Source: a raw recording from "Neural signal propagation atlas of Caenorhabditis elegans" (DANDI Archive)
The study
The authors activate single head neurons of immobilized but awake C. elegans with a cell-sized two-photon spot, usually about every 30 s, while imaging calcium across the head, to measure how activity passes between neurons and compare this with the anatomical wiring.

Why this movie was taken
It is a 59 s excerpt of one recording of many, collected to cover many neuron pairs; it was not chosen for what it shows. Worm 71 is an L4 with wild-type background (AML462), expressing nuclear GCaMP6s and the light-activated actuator GUR-3/PRDX-2 throughout its neurons. Left: fluorescence; small spots are neuronal nuclei, brighter with more calcium. Right: dF/F against the first 8 s, orange up, blue down, saturating at +/-100%, each frame averaged with the one before. A ring marks the aim from 3 s before a pulse, red during it: AWCON at 7.7-8.2 s, AVAR at 39.2-39.7 s. Each frame is a maximum projection of about 25 smoothed planes, 2 volumes/s, so depth is lost. Motion and bleaching are uncorrected; movement gives paired orange and blue edges, and a flash only during a pulse may be laser artefact. Scale not recorded; the view may be rotated or mirrored.

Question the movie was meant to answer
Does calcium change in the targeted neuron or in other neurons around each pulse, and if so where, when and in which direction?

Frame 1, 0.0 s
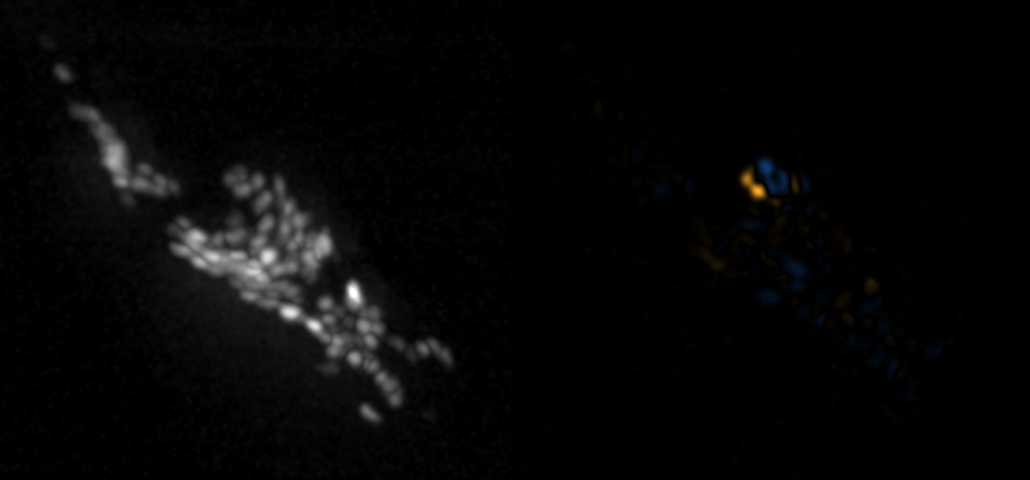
The head ganglia of this awake, immobilized L4 worm form a dense network of small neurons that wire together mainly in the nerve ring, through chemical synapses and gap junctions; neuropeptides add slower signalling beyond those contacts. GCaMP6s sits in the nuclei, so each spot reports one neuron's calcium, a delayed and smoothed proxy for its voltage, while axons and synapses stay dark. The small chain, which thins out into single nuclei at its free end, is probably the retrovesicular ganglion leading into the ventral cord. The nerve ring would then pass nearer the opposite end, between the main mass and the looser cluster there, which is probably the anterior ganglion.

The experiment will use light on GUR-3/PRDX-2 to depolarize AWCON, an olfactory neuron known to be activated by odour removal, and later AVAR, a command interneuron that promotes reversals. It asks whether either neuron's calcium rises and which partners follow, up or down.

No pulse has been given, and most nuclei lie close to their baseline. A few are much brighter, which may mean higher resting calcium or simply more sensor or overlapping nuclei. The strongest deviation, adjacent apparent gains and losses in a small group at the edge of the main mass, is best explained by that tissue sitting slightly displaced from its average position, not by opposite calcium changes in neighbours. The network therefore looks quiet, with some residual movement.

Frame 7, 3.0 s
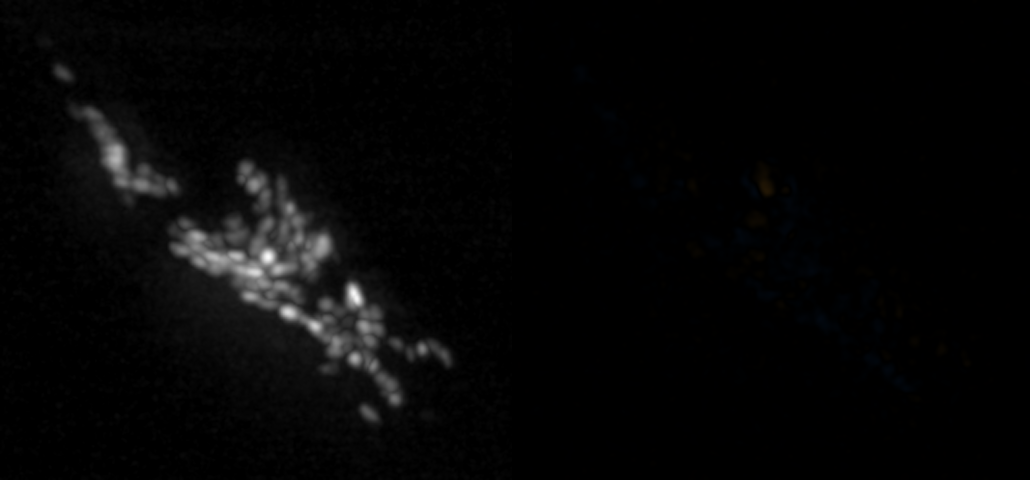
The network stays near its resting calcium level before any stimulation, and the main event is mechanical. Within about the first second, the small group of nuclei at the edge of the main mass shifts and packs into a narrower cluster, then largely holds that arrangement. Its strong paired gain and loss fades over the same second. This supports the earlier reading of displacement: nuclear GCaMP6s usually takes seconds to decay, and real calcium signals would not need to fade as the cells move. Because only this group moves clearly, the tissue probably deformed locally, perhaps pushed by a pharyngeal or head-muscle contraction in the awake animal, though neither muscle is visible.

Elsewhere, weak ups and downs come and go between volumes, with no neuron showing a sustained rise or fall. This does not mean the neurons are silent: steady activity is absorbed into the baseline, which includes these seconds. Responses near this mobile group will need particular caution.

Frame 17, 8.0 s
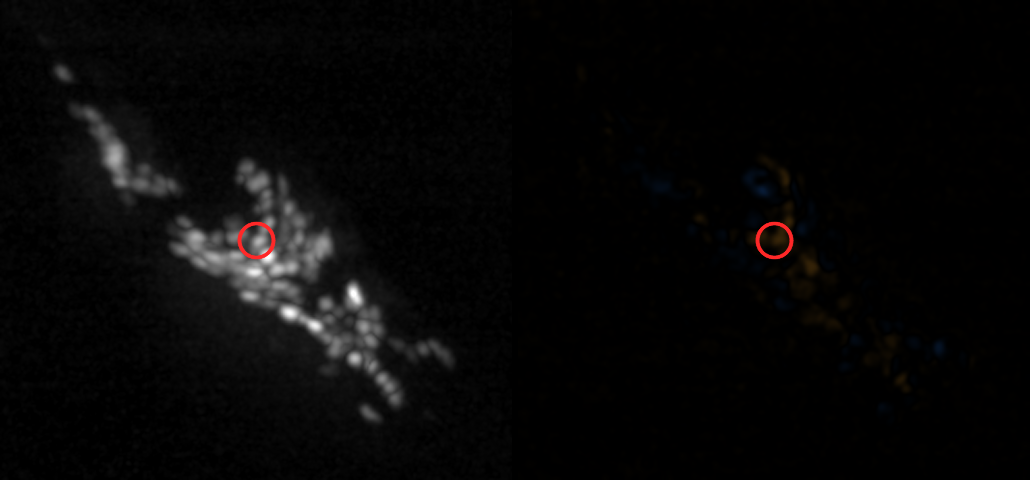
AWCON is now being driven by light, but its nucleus shows only a faint gain, so a response is not yet established. GUR-3/PRDX-2 should depolarize the cell and let calcium in, and nuclear GCaMP6s would report that with a delay. A first-volume rise this small could be the start of a response, a laser artefact or movement, since weak paired edges appear in nearby tissue at the same time. Only a signal that outlasts the pulse would separate these.

Several nuclei between the target and the far end of the main mass were already slightly raised more than a second before the pulse, so AWCON did not start those gains. They may be spontaneous activity or a slight tissue shift.

The mobile edge group did not hold its arrangement, as I suggested earlier: its paired gain and loss swaps sides between 4.0 and 5.5 s, then weakens. This fits back-and-forth displacement, probably muscle-driven, better than alternating calcium in neighbouring neurons.

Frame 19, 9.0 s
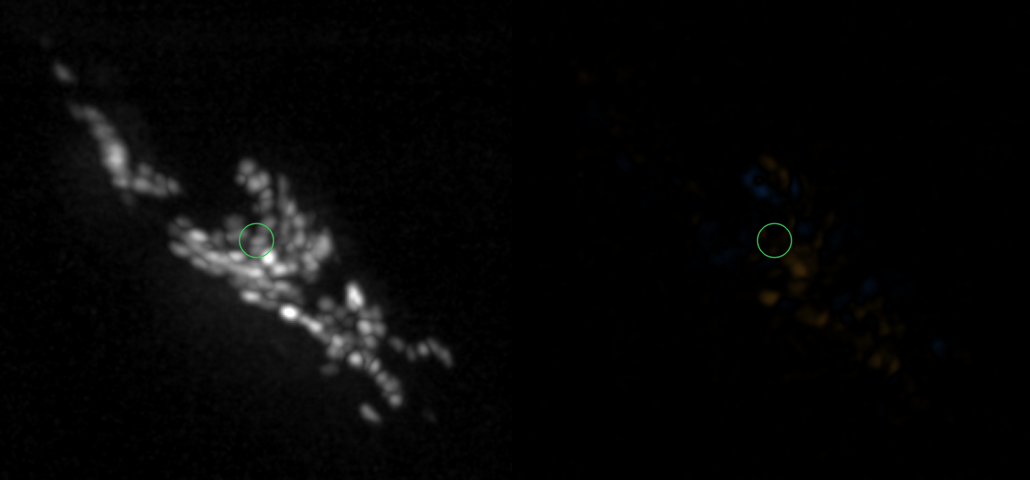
AWCON shows no calcium rise at the centre of the aim that clearly outlasts its stimulation. Its faint gain lingers at 8.5 s, when the display still averages in the pulse volume, and is almost gone by 9.0 s. GCaMP6s in a nucleus normally takes longer than that to decay, so the earlier gain was more likely laser artefact or slight movement than the start of a response. A later rise remains possible, because calcium must accumulate and reach the nucleus: in another recording of this dataset, a stimulated ADLR nucleus began to brighten only about a second after its pulse. The light may also have depolarized AWCON too weakly, or missed it.

Among other neurons, one small spot a short distance from AWCON, toward the far end of the main mass, gains a little by 9.0 s. It was already faintly raised at 6.5-7.0 s, before the pulse, so AWCON did not start its rise, and it fluctuates between volumes. The other nuclei raised beforehand also stay weakly raised, which fits ongoing activity or a small displacement. The mobile edge group still shows its paired gain and loss.

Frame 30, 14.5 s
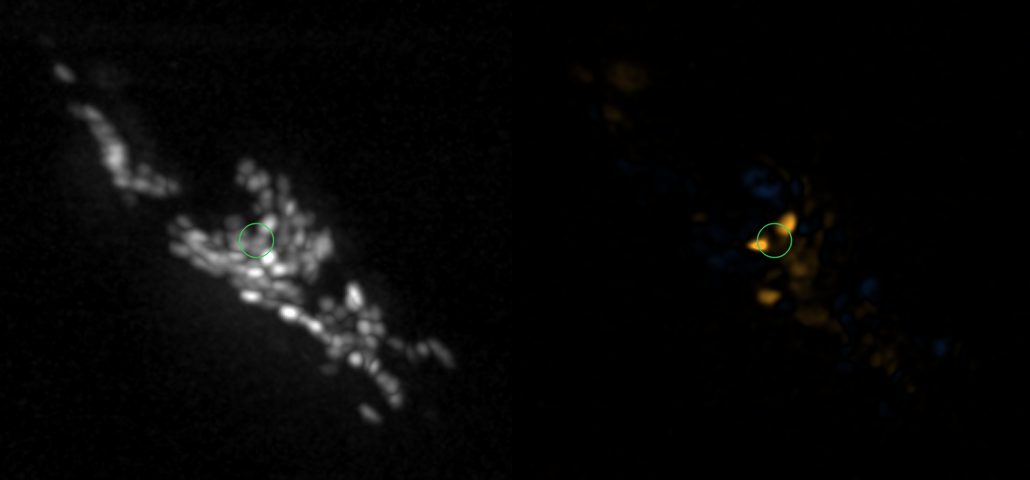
Two sites right beside the AWCON aim point now gain calcium, one after the other, making them the first convincing calcium signals after the pulse. The first, at the aim's edge on the side toward the small chain of nuclei, begins at about 9.5 s, little more than a second after the pulse ends, and climbs smoothly to roughly three times its baseline fluorescence by 14 s. The second, on the side toward the mobile group, starts at about 13 s and is strong by 14.5 s. Tissue near the first site shifts slightly at 11 s, but both gains outlast that shift and the laser by seconds, so displacement or artefact is unlikely.

The aim's centre gains only weakly and variably. The first site's delay and slow climb resemble a direct response: in another recording of this dataset, a stimulated ADLR nucleus also brightened from about a second after its pulse, over a few seconds. It could therefore be AWCON itself with the aim slightly off, or a cell at another depth reached by the light; a partner of AWCON or spontaneous activity also fits. The second cell starts nearly 5 s after the pulse, so indirect or spontaneous activation is more plausible there.

The spot toward the far end of the mass, already rising before the pulse, keeps fluctuating upward. Beyond the small chain, a much larger, dim round body also brightens from about 10 s; its size suggests it is not a neuron.

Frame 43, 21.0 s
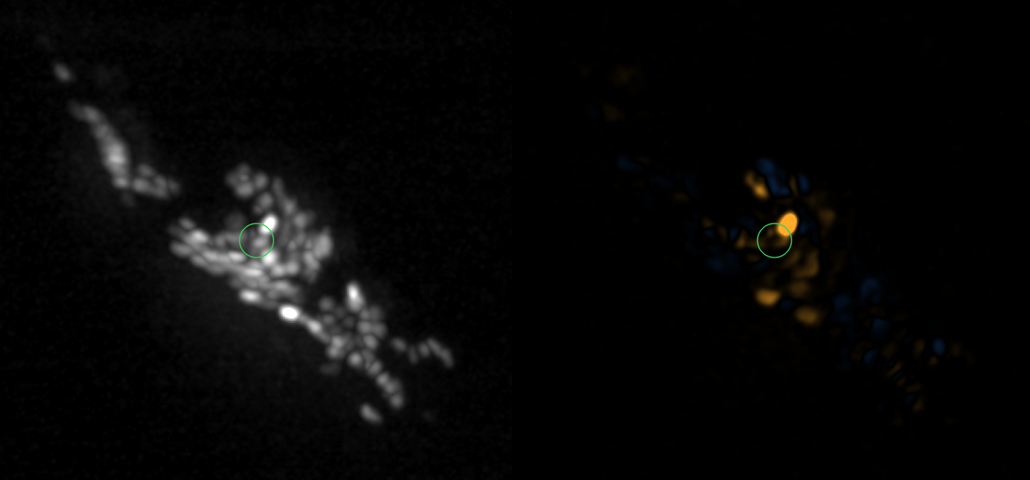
The two cells beside the AWCON aim now part ways. The first, toward the small chain, loses most of its calcium signal between 15.5 and 19 s and is close to baseline by 21 s, a decay slow enough to fit calcium clearance and GCaMP6s unbinding after a transient. The second, toward the mobile group, climbs steeply to about 16 s and then holds or creeps upward. Its gain saturates the display, but its nucleus also becomes one of the brightest in the raw fluorescence.

A rise that starts about 5 s after a half-second pulse and is still held 13 s after it suggests continuing calcium entry, perhaps from sustained depolarization, recurrent input or lingering GUR-3/PRDX-2 signalling. Different time courses argue against one shared artefact, but do not show that AWCON drove either cell.

Farther along the mass, two nuclei hold moderate gains, possibly slower network activity, although the first was rising before the pulse. Weak losses nearby are too variable to call inhibition. The mobile group's paired gain and loss returns at 16.5 and 21 s, consistent with repeated movement. The large, dim round body beyond the small chain stays bright until about 19 s and is fading by 21 s; being so large it is probably not a neuron, and its rise and fall say little about the circuit.

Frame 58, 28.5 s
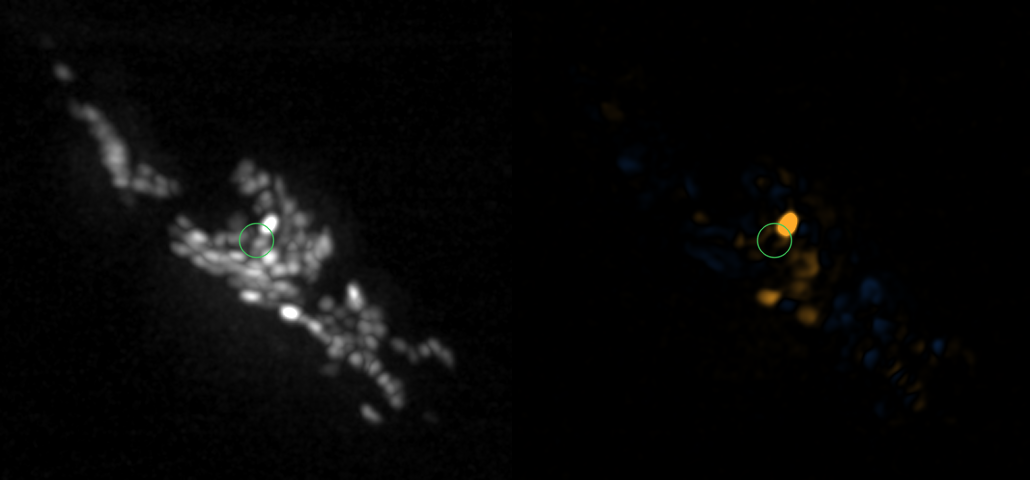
The network settles into a sustained state rather than recovering: the neuron beside the AWCON aim, toward the mobile group, stays highly active about 20 s after the pulse. Its dF/F remains saturated, which could hide a modest decline, but its nucleus also stays among the brightest in the raw fluorescence. GCaMP6s unbinding alone should have let the signal fall by now, so calcium entry probably continues. Many C. elegans neurons hold graded or plateau depolarizations, which could be self-sustained or maintained by recurrent input. The earlier, transient neighbour shows no second rise.

Farther along the mass, the two moderately raised nuclei hold their gains. Beyond them, weak losses now recur in the same nuclei across the interval, so they are steadier than I suggested; slow calcium decline, bleaching and a small lasting displacement all remain possible.

The mobile group's paired gain and loss fades by 22 s, returns at 27 s and fades again, consistent with intermittent movement.

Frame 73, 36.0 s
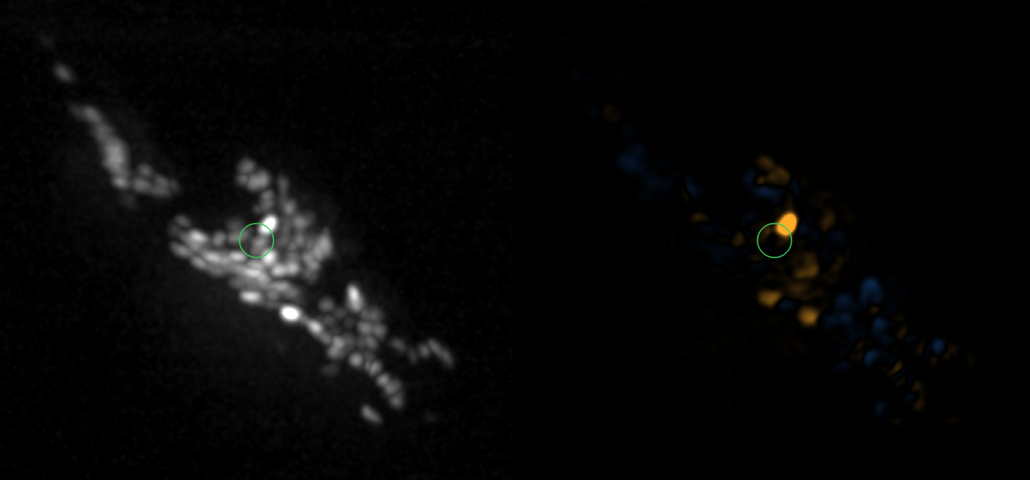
The network carries its sustained state through to just before the AVAR stimulation, so AVAR's pulse will reach a circuit that is already active. The neuron beside the AWCON aim stays saturated in dF/F and bright in raw fluorescence nearly 28 s after that pulse, without a clear decline. This strengthens the case for maintained calcium entry, although its source remains unknown.

The two moderately raised nuclei farther along hold their gains less steadily than I suggested. At 31 and 36 s the first weakens while the second strengthens, when the mobile group's paired gain and loss is also evident. Shared tissue movement probably explains much of this exchange, perhaps on top of genuinely raised calcium.

Beyond them, the same nuclei keep their weak losses. Bleaching alone should dim neurons more widely, so a regional calcium decline or lasting displacement fits better; inhibition remains unproven.

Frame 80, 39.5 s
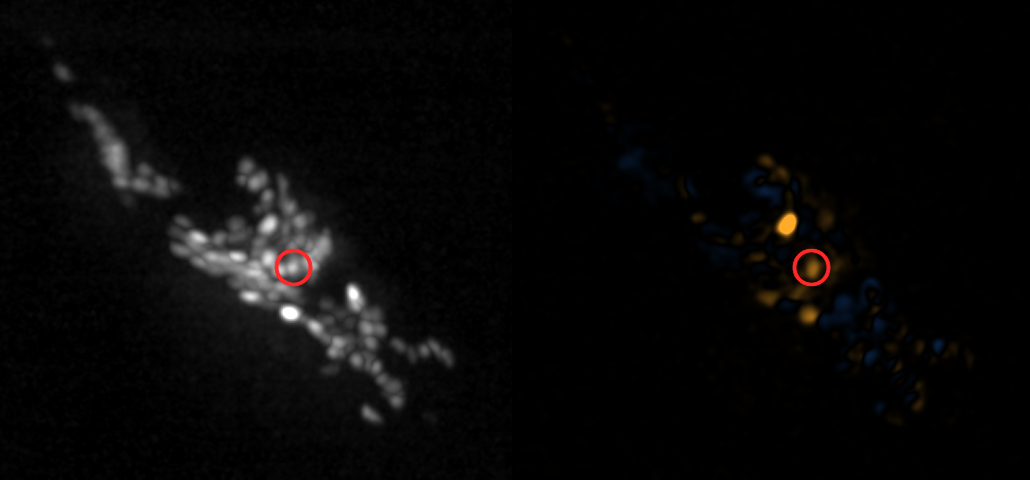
AVAR's stimulation is now under way, but no light-driven rise is visible yet. A nucleus at its aim point already had a moderate gain at 36.5 s, almost 3 s before the pulse, and is no clearly stronger at 39.5 s. If this is AVAR, its calcium may already have been up; in other recordings AVA alternates between sustained high and low states linked to reversal commands. A response would then have to add to that level, and the pulse itself is too short a time for nuclear calcium to show one.

Part of this gain is probably mechanical. It had stepped up within one volume at 36.0 s, just as the two moderately raised nuclei traded brightness, which points to a tissue shift more than to a neuron gradually switching state. At 38.0 s it spreads and weakens as one of those nuclei briefly brightens, then both return within a volume or so.

The neuron beside the former AWCON aim stays saturated in dF/F, but at 39.5 s its raw fluorescence dims and its gain covers a smaller area. This may be the first sign of its plateau ending, although a single volume could also reflect movement, and it is too early to credit AVAR.

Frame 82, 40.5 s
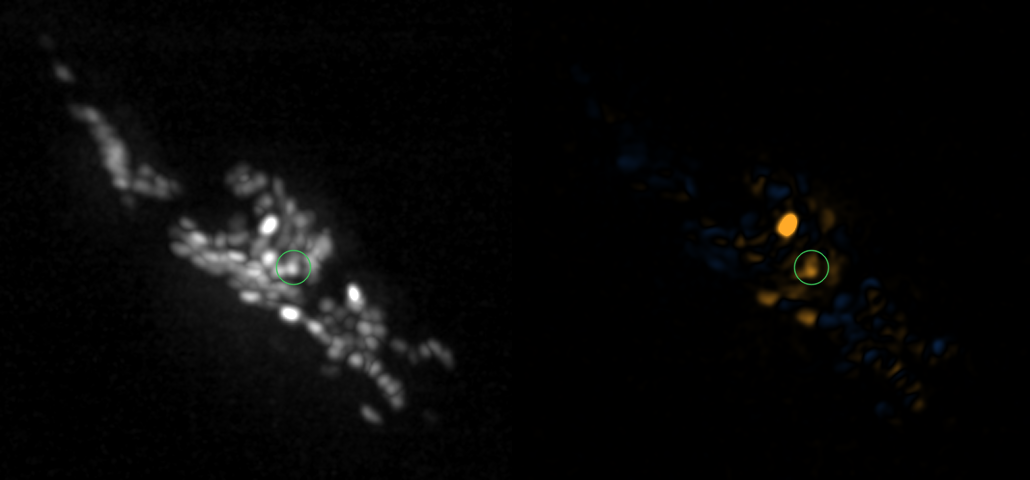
AVAR shows no clear response in the first second after its pulse. The gain at its aim point, already present beforehand, remains moderate. By 40.5 s it is perhaps slightly stronger, but its peak has also moved toward the aim's edge, so a tissue shift explains this as well as new calcium entry. Slow GUR-3/PRDX-2 signalling, and the delay before calcium reaches the nucleus, could still bring a later rise.

The tissue is moving just now: the mobile group's nuclei spread and rearrange between 40.0 and 40.5 s, and their paired gain and loss changes pattern. Weak losses appear at the same time across the part of the main mass facing the small chain, so they are more likely displacement than rapid inhibition by AVAR.

The highly active neuron beside the former AWCON aim regains its raw brightness by 40.5 s. Its dimming at 39.5 s was therefore not the end of its plateau, but probably brief movement. The two moderately raised nuclei keep their gains, so no partner of AVAR visibly follows yet.

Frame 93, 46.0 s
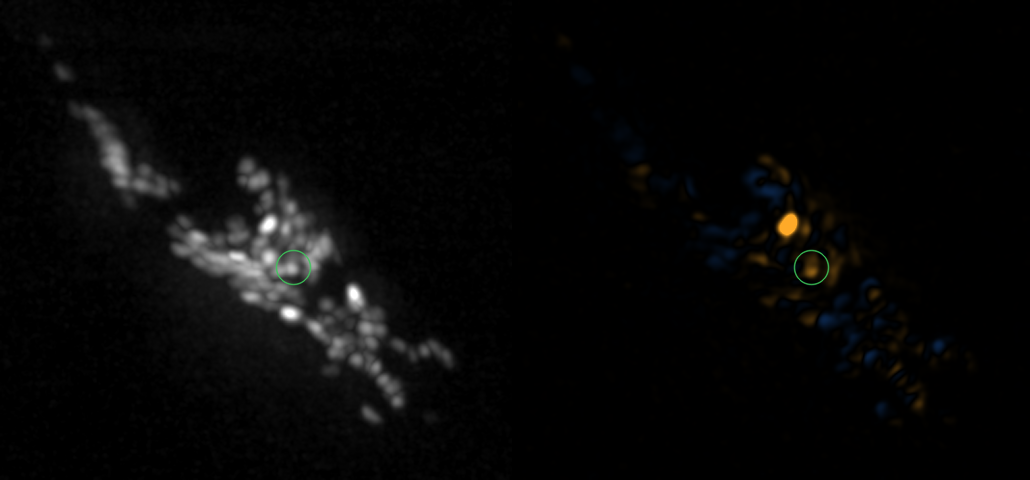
A new neuron begins to gain calcium a few seconds after AVAR's pulse, although AVAR itself shows no convincing light-driven rise. The new cell lies directly beside the plateau neuron, on the side away from the small chain. It had sat slightly below its starting level for half a minute, lifts between about 41 and 43 s and is moderately raised by 46 s, with no matching loss beside it. That delay is short enough for a downstream response, but with one trial spontaneous recruitment, or spread from the plateau neuron, fits as well. A dim nucleus at the outer edge of the mass also starts to gain at about 43 s, less certainly because the tissue is slowly shifting.

The gain at AVAR's aim stays moderate to 44 s, then is slightly weaker by 45-46 s, so the possible strengthening at 40.5 s did not build into a response. The light may have depolarized AVAR too little or missed it; if AVAR was already active, further calcium entry could also have been small.

The plateau neuron beside the former AWCON aim stays saturated in dF/F throughout. The two moderately raised nuclei weaken together by 46 s. Their calcium may be falling, but slow displacement contributes, and this is not good evidence for inhibition by AVAR. The mobile group packs into a narrower cluster by 41.5 s and then holds, keeping its paired gain and loss.

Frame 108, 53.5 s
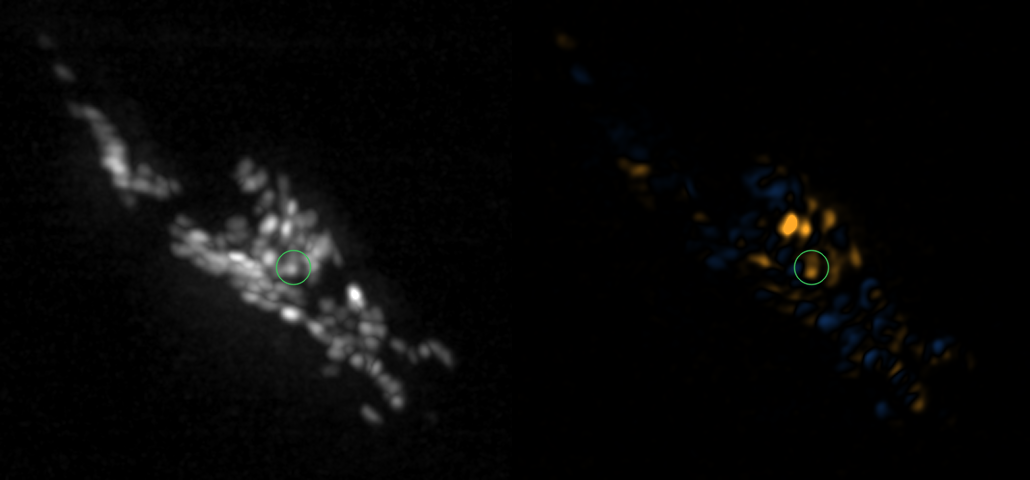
The neuron directly beside the plateau neuron, on the side away from the small chain, now fully joins the active state. It continues the ramp that began a few seconds after AVAR's pulse, pauses at 48-49 s, then steps up at 50 s and stays high. Its nucleus also brightens in raw fluorescence and no comparable loss appears beside it, so calcium entry is more likely than displacement. Two other nuclei farther toward that edge gain over the same seconds. The outermost, very dim, keeps climbing from its start at about 43 s; slow displacement may contribute to both, because the tissue drifts gradually.

The onset soon after AVAR's pulse makes a slow or multistep effect of that stimulus possible. AVAR's own gain still fluctuates, with a brief peak at 51.5-52 s, so it does not show that AVAR drove the change. With one trial, spontaneous recruitment or spread from the plateau neuron fits as well.

The plateau neuron looks dimmer in raw fluorescence at 53.5 s and its saturated area is smaller than before. The dimming is one of several single-volume dips, also seen at 49, 50.5 and 52.5 s, so it is more likely movement through the imaging planes than the end of the plateau; a modest underlying decline remains possible.

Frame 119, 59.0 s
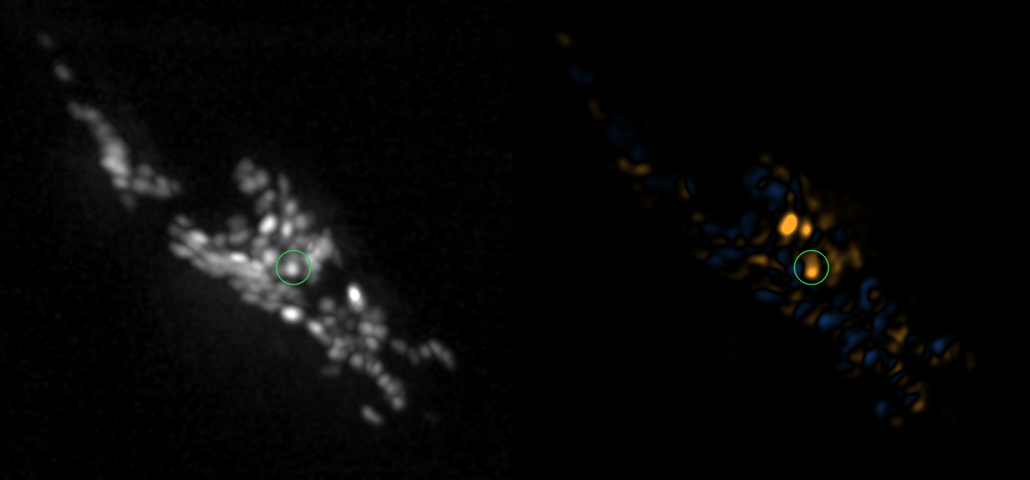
The network ends in its sustained active state, and the gain at AVAR's site is among its strongest at the very end, matching its brief peak at 51.5-52 s. It does not climb steadily: the nucleus brightens at 55.5-56 s, fades at 57-58 s and brightens again at 59 s. Swings this quick suggest small movements on top of raised calcium. A late rise in AVAR is possible, but almost 20 s after the pulse its timing does not tie it to the light.

The plateau neuron keeps alternating between bright and dimmer volumes while its dF/F stays saturated, so calcium entry probably continues, perhaps at a modestly lower level. Its newly recruited neighbour fluctuates but remains clearly raised. Of the two nuclei farther toward the edge, the nearer loses much of its gain by 59 s, while the outermost, very dim one stays near twice its baseline fluorescence; slow displacement could still explain that. The mobile group flips once, at 54.5 s, and returns by the next volume, consistent with a brief muscle twitch.

Overall, neither target shows a prompt rise at its aim that outlasts the pulse. The site at the edge of AWCON's aim comes closest to a delayed direct response. The other convincing gains arise later in nearby cells, and one trial per target cannot separate evoked from spontaneous activity or establish inhibition.

